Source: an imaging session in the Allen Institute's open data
# A motor cortex neuron that earns water quietly and bursts afterwards

For 21 minutes, one neuron in a mouse's motor cortex controlled the animal's access to water. When the cell was active, a water port moved towards the mouth. Such a neuron is expected to fire harder and harder while the port is waiting to be moved. This one did not. It won two trials in three with modest activity that never grew. Its strongest activity came about four seconds after the water arrived, when most of its neighbours had gone quiet and firing could only delay the next trial.

Reward was a turning point for this patch of cortex. Drinking quieted most of the recorded cells, including two whose activity otherwise ran on into the next trial. Reward was also followed by a fivefold larger response of the controlling neuron to the next start signal. All of this comes from one session in one mouse, and the mechanisms offered are interpretations.

## The circuit and the task

The cells lie 125 µm deep in primary motor cortex, in upper layer 2/3. Excitatory neurons in this layer combine sensory and other long-range input, excite one another, and feed the deeper neurons that carry commands out of the cortex. In this eight-month-old female they expressed the calcium indicator GCaMP6s. Twenty-eight cells chosen by the experimenter were followed at about 19 frames per second, for four minutes of rest and then through the task. Activity is given as ΔF/F, the percentage by which fluorescence exceeds a cell's quiet baseline, and includes some glow from surrounding fibres. Such imaging misses most isolated spikes (Huang and colleagues, eLife, 2021), so a quiet cell need not be silent.

Each trial began with the port withdrawing and a tone sounding. One cell, the conditioned neuron, then had ten seconds to bring the port 6 mm closer, in eleven steps. The brighter the cell, the faster the steps came. If the port arrived, a lick released water. Otherwise the trial timed out as a miss. In either case the next trial could not start until the cell was quiet.

Every trial was also followed by a slot for blue-light stimulation, typically 2.5 seconds long, which opened 2.25 seconds after a reward or straight after a time-out. The cells dimmed by a few per cent while it lasted, so some equipment did switch, but the records do not say whether light reached the brain.

The mouse won 55 of 82 completed trials. Neural measurements use 79 of them, 52 rewards and 27 misses, because the signal was interrupted at the start. The mouse's earlier training is unknown.

## The conditioned neuron peaks after the reward

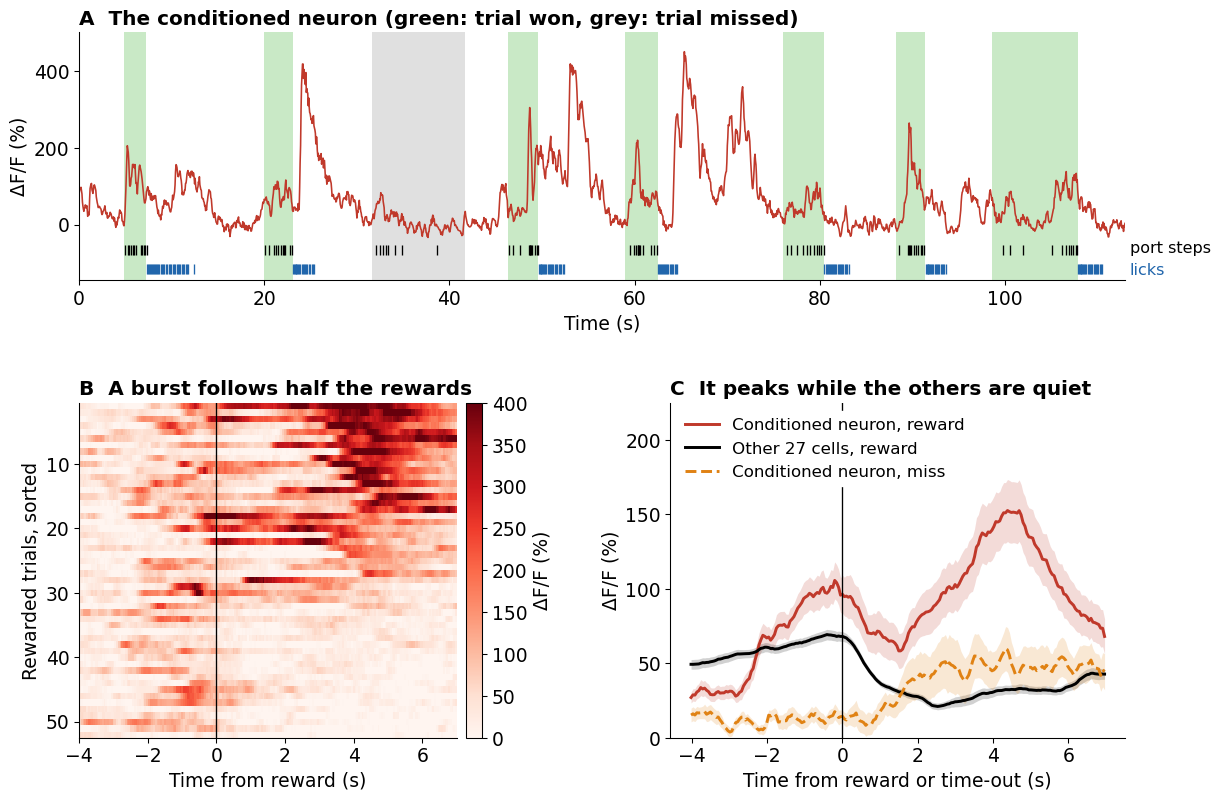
The conditioned neuron had two peaks around a reward (panel C; shading in the averages is the standard error). The first reached about 100% as the port arrived, and the rules guarantee some such peak. The cell then subsided for a second and a half before climbing to about 150%, 4.5 seconds after the reward. Nothing in the task asked for this second peak.

The average hides a large event that happened on only some trials (panels A and B). Between about two and six seconds after the water, the cell exceeded 200% on 26 of 52 rewarded trials, twice as often as in a random four seconds. After a miss, which selects for a quiet cell, it did so only 3 times in 27. Over all rewards the median late peak was 190%, little above the 160% reached while winning. The difference lay in the largest events: the cell passed 300% after 20 rewards, but during only five winning trials.

Some late activity simply continued the burst that had won the trial, but fresh bursts also became more likely. In that late window they began at a rate of 6.4 per minute of quiet time, against 1.7 during trials (p < 0.01), 1.8 after misses and 2.3 at rest. These 14 bursts began between 2.7 and 4.4 seconds after the reward, and five others began earlier, during drinking. Eleven of the 14 began after the bout of licking had ended, although their timing did not clearly follow the last lick.

The bursts were costly. The wait from a reward to the next trial was typically 7.2 seconds without one and 11.2 seconds with one, and once reached 39 seconds. Altogether the mouse spent about three minutes waiting for this cell to settle, two of them after these bursts. The habit persisted, following 15 of 27 rewards in the first half of the session and 11 of 25 in the second.

Glow from surrounding tissue is an unlikely source, because most other cells were dim at that time. Only two were clearly above their own average in the late window. Brain motion accounted for just 4% of the conditioned neuron's variation.

One rival remains open, because the late bursts overlapped the light slot. The same slot followed misses and seldom brought a burst, and the cell made equally large bursts at rest. Light alone is therefore a poor explanation, though light combined with reward cannot be excluded.

My guess is that the cell takes part in something the mouse does on finishing a drink, such as swallowing or resettling a paw. It could also be rebounding from inhibition during drinking. Or the bursts may be a by-product of conditioning: in a larger study of this task, activity after reward delayed the next trial more as learning progressed (Daie and colleagues, bioRxiv preprint, 2026).

## Small signals were enough, and they did not grow

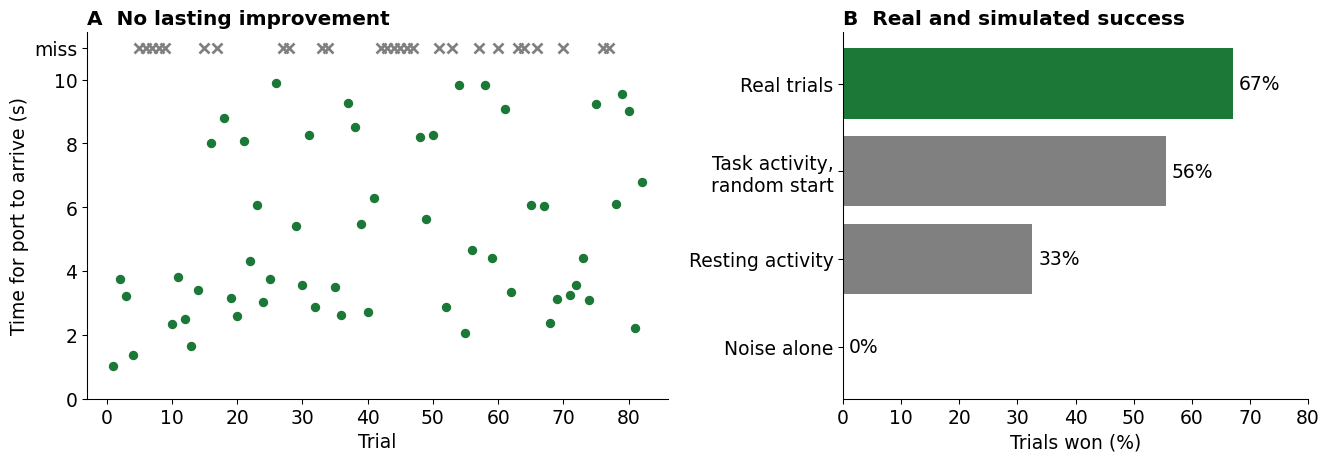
Across many mice, Daie and colleagues found that conditioned neurons roughly double their activity within 40 trials, and gain more than their neighbours do. At first the behaviour here seems to agree. The mouse won 5 of its first 10 trials and 24 of the next 30. But it had won the first four outright, and after trial 40 it won only 26 of 42. Successful trials became no faster, taking a median of 3.6 seconds in the first half of the session and 5.6 in the second (panel A).

The neuron shows no sign of learning. Its mean activity during trials was 58% in the first half and 44% in the second, with no reliable trend overall or within the first 40 trials. None of the other 27 cells grew reliably more active either.

Little was demanded of it. The port began to move when fluorescence was 42% above baseline, and the measurement noise in single frames had a standard deviation of 27%. A simulation of the port, which reproduces 75 of the 79 real outcomes, shows what that implies (panel B). Noise alone supplied about four of the eleven steps, though never a reward. The cell's resting activity would have won about 33% of trials, a rough figure from so short a rest. Its task activity, started at random quiet moments, would have won 56%, against the real 67%.

So the cell did better than its resting activity predicts, but real trial timing added only modestly. Ten of the 52 rewards came without it ever reaching 100%, as the port crept in over a median of 8.7 seconds. A plausible reason for the lack of learning is that water came so often after faint activity that it said little about which neuron had earned it.

## Drinking quiets most of the population

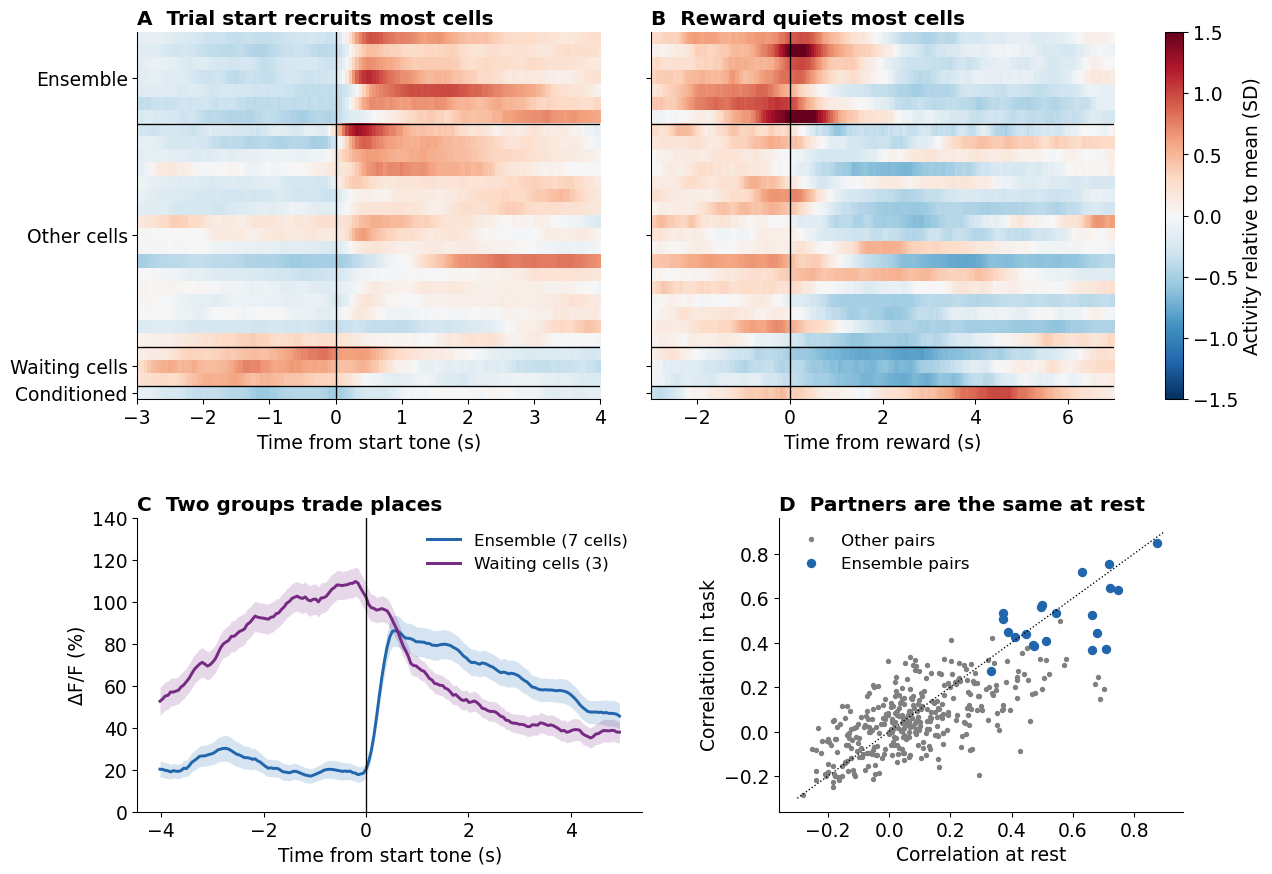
When the water arrived, the mouse licked about eight times a second for a little over two seconds, and most of the recorded cells turned down (panel B, one row per cell). The other 27 cells averaged 67% in the second before reward and 25% between 1.5 and 3 seconds after it. The fall occurred on 50 of 52 trials, and it reached a similar level early and late in the session.

Of all 28 cells, 23 fell and only one rose, judged against randomly shifted event times. Seventeen dropped below their own session average. A time-out produced a much smaller decline, from 53% to 39%. The brain moved less than a micrometre in depth on average during drinking, and the fall remained when measured motion was discounted. It was nearly complete before the light slot opened.

Most of these cells are therefore unlikely to drive sustained licking, although several peaked just as it began. Many are active while the mouse is trying to get water, and stop when it succeeds. Other work has found that pyramidal neurons in motor cortex respond to a novel reward but habituate with training, while inhibitory neurons acquire more reliable cue and reward responses (Lee and colleagues, eLife, 2022). Inhibition could therefore contribute. However, the trough was only a little below the resting average of 33%, so a withdrawal of excitatory drive may explain most of it.

## The trial recruits an ensemble that already existed

The start of a trial brightened 20 of the 28 cells within a second (panel A). About ten percentage points of the rise were common to nearly all cells and could be glow, but ten cells rose by more than 30. Seven of the responding cells formed a tight ensemble, which reached half its peak 0.23 seconds after the tone. Its members had an average pairwise correlation of 0.51, against 0.06 for all other pairs. Two were so alike that they may be parts of one neuron.

The same seven were just as tightly linked during rest, before the first trial, with a correlation of 0.56. Across all 378 pairs of cells, resting correlations predicted task correlations well (r = 0.73; panel D). The task called up a grouping that was already there.

The ensemble probably accompanies a body movement. It tracked small displacements of the brain (r = 0.44), which could account for between a tenth and a third of its start response. It is unlikely to be merely an optical effect, since its members stayed correlated at 0.42 after allowing for both motion and the activity of the other cells.

The conditioned neuron was a part-time associate. It correlated with the ensemble at 0.37 during trials and 0.30 at rest, but only 0.05 between trials. This suggests two sources of drive: a shared one that yields the small signals that win water, and a separate one that yields the large late bursts. Some of the small shared signal could be fluorescence from neighbouring fibres, which would have moved the port just as well.

## Three cells build up while the mouse waits

Three cells ran opposite to the ensemble (panel C). They were almost completely quiet during drinking, at 3%, and their average then climbed to 105% just before the next trial. That is about twice their resting average. The start of the trial turned them down, to 44% within two to four seconds. They also fell on trials that ended without water, so drinking was not needed to stop them.

Their climb did not keep a fixed schedule. It came later when the mouse licked for longer or the conditioned neuron was active. On the 15 occasions when the wait after a reward exceeded 11 seconds, they averaged only 32% at six seconds, half their level on shorter waits. They then rose every time, past the usual starting time, to average 101% at ten seconds.

Cells active before the trial are of special interest, because Daie and colleagues found that learning-related changes in connectivity concentrate in them, and likened their activity to motor preparation. Here their level before a trial predicted neither the conditioned neuron's response nor the time to success (both correlations −0.05). They also opposed the ensemble at rest (r = −0.22), when there was no trial to prepare for. They may signal time spent keeping still. If they are preparatory, there is no sign that their preparation reached the conditioned neuron in this session.

## The next response is stronger after a reward

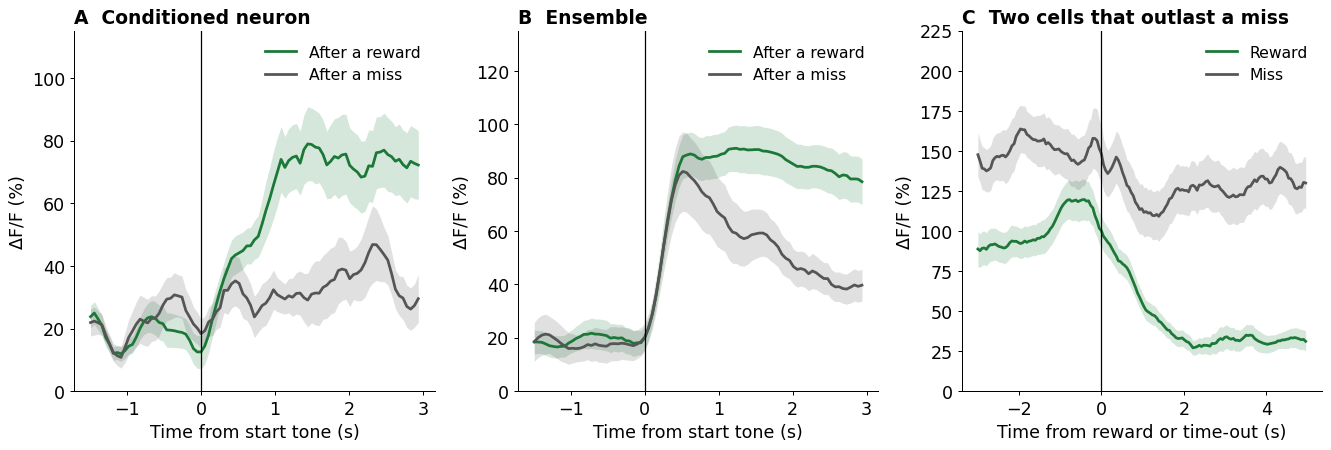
The conditioned neuron's response to the start of a trial depended on how the last one had ended (panel A). One to two seconds after the tone, it had risen by 56 percentage points if the previous trial was rewarded and by only 11 if it was missed (p < 0.001). It began from nearly the same level in both cases. The pause was about three seconds longer after rewards, but the difference remained for pauses of similar length.

The influence lasted one trial. The outcome two trials back made almost no difference (42 against 38 points), which argues against a slow drift between good and bad spells. The effect held among trials that were themselves won (70 against 23). It was clear in the second half of the session but uncertain in the first. It did not depend on whether the cell had produced its late burst.

This mattered for the mouse. Counting misses as the slowest trials, the port took a median of 5.8 seconds to arrive after a reward and 9.8 seconds after a miss (p = 0.02). Success rates were 74% and 52%, a difference too uncertain to stand alone (p = 0.08).

The ensemble hints at where the difference arises (panel B). Its first response was the same after rewards and misses, at 45 and 46 points. A second later it was holding up after rewards and fading after misses (70 against 41, p = 0.04). The brain was also displaced more on trials that followed a reward. The start signal thus seems to reach the ensemble equally well in both cases, while a recent reward may help sustain the action it sets off.

There is a sensory alternative. After a reward the port withdraws from right beside the mouth, which is a stronger stimulus. Yet after the eight near misses, when the port had come within two steps, the conditioned neuron still rose by only 11 points. I favour a brief gain in motivation, but the two accounts cannot be fully separated here.

## Two cells outlast a miss but not a reward

Two other cells carried the last outcome across the gap between trials (panel C). In the two seconds before a new trial, one stood at 157% after a miss and 42% after a reward. The other stood at 88% and 15%. From the population in that period, excluding the conditioned neuron, the previous outcome could be read with 80% accuracy on held-out trials, where chance is 50%. Without these two cells, accuracy was 67%. The coming outcome could not be read at all (50%).

Layer 2/3 of motor cortex is known to contain separate cells that report successful and failed reaches (Levy and colleagues, Neuron, 2020). These two look like failure cells, but failure did not switch them on. They already averaged 153% before the time-out. They were also active late in slow successful trials, the first at about 95% and the second at about 180%. Two to four seconds after water they averaged 34%. At the same delay after a time-out they were still at 127%. Over the eight longest waits after a miss the first cell stayed on, while the second faded to a third without any water.

No recorded cell rose detectably in the first second after a time-out, although one waiting cell then doubled its activity. In these two cells, what looks like a memory of failure is probably an ongoing state, perhaps a posture or an expectation of water, that drinking cuts short.

## What this session adds up to

Every one of the 28 cells changed in brightness with the trial start, the port's approach or drinking. Because they were picked by hand, this says nothing about how many indifferent cells lay between them. Body movement and arousal were not measured directly here, so any of these signals may reflect what the body was doing.

Within those limits, the circuit ran through a repeating cycle. Waiting cells built up, a pre-existing ensemble took over at the start signal, and both were quiet during drinking. The conditioned neuron earned its rewards from a small share of that cycle, and the share was larger just after a success. That trial-to-trial gain never accumulated into learning, and most of the cell's largest bursts came when they were of no use to the mouse.

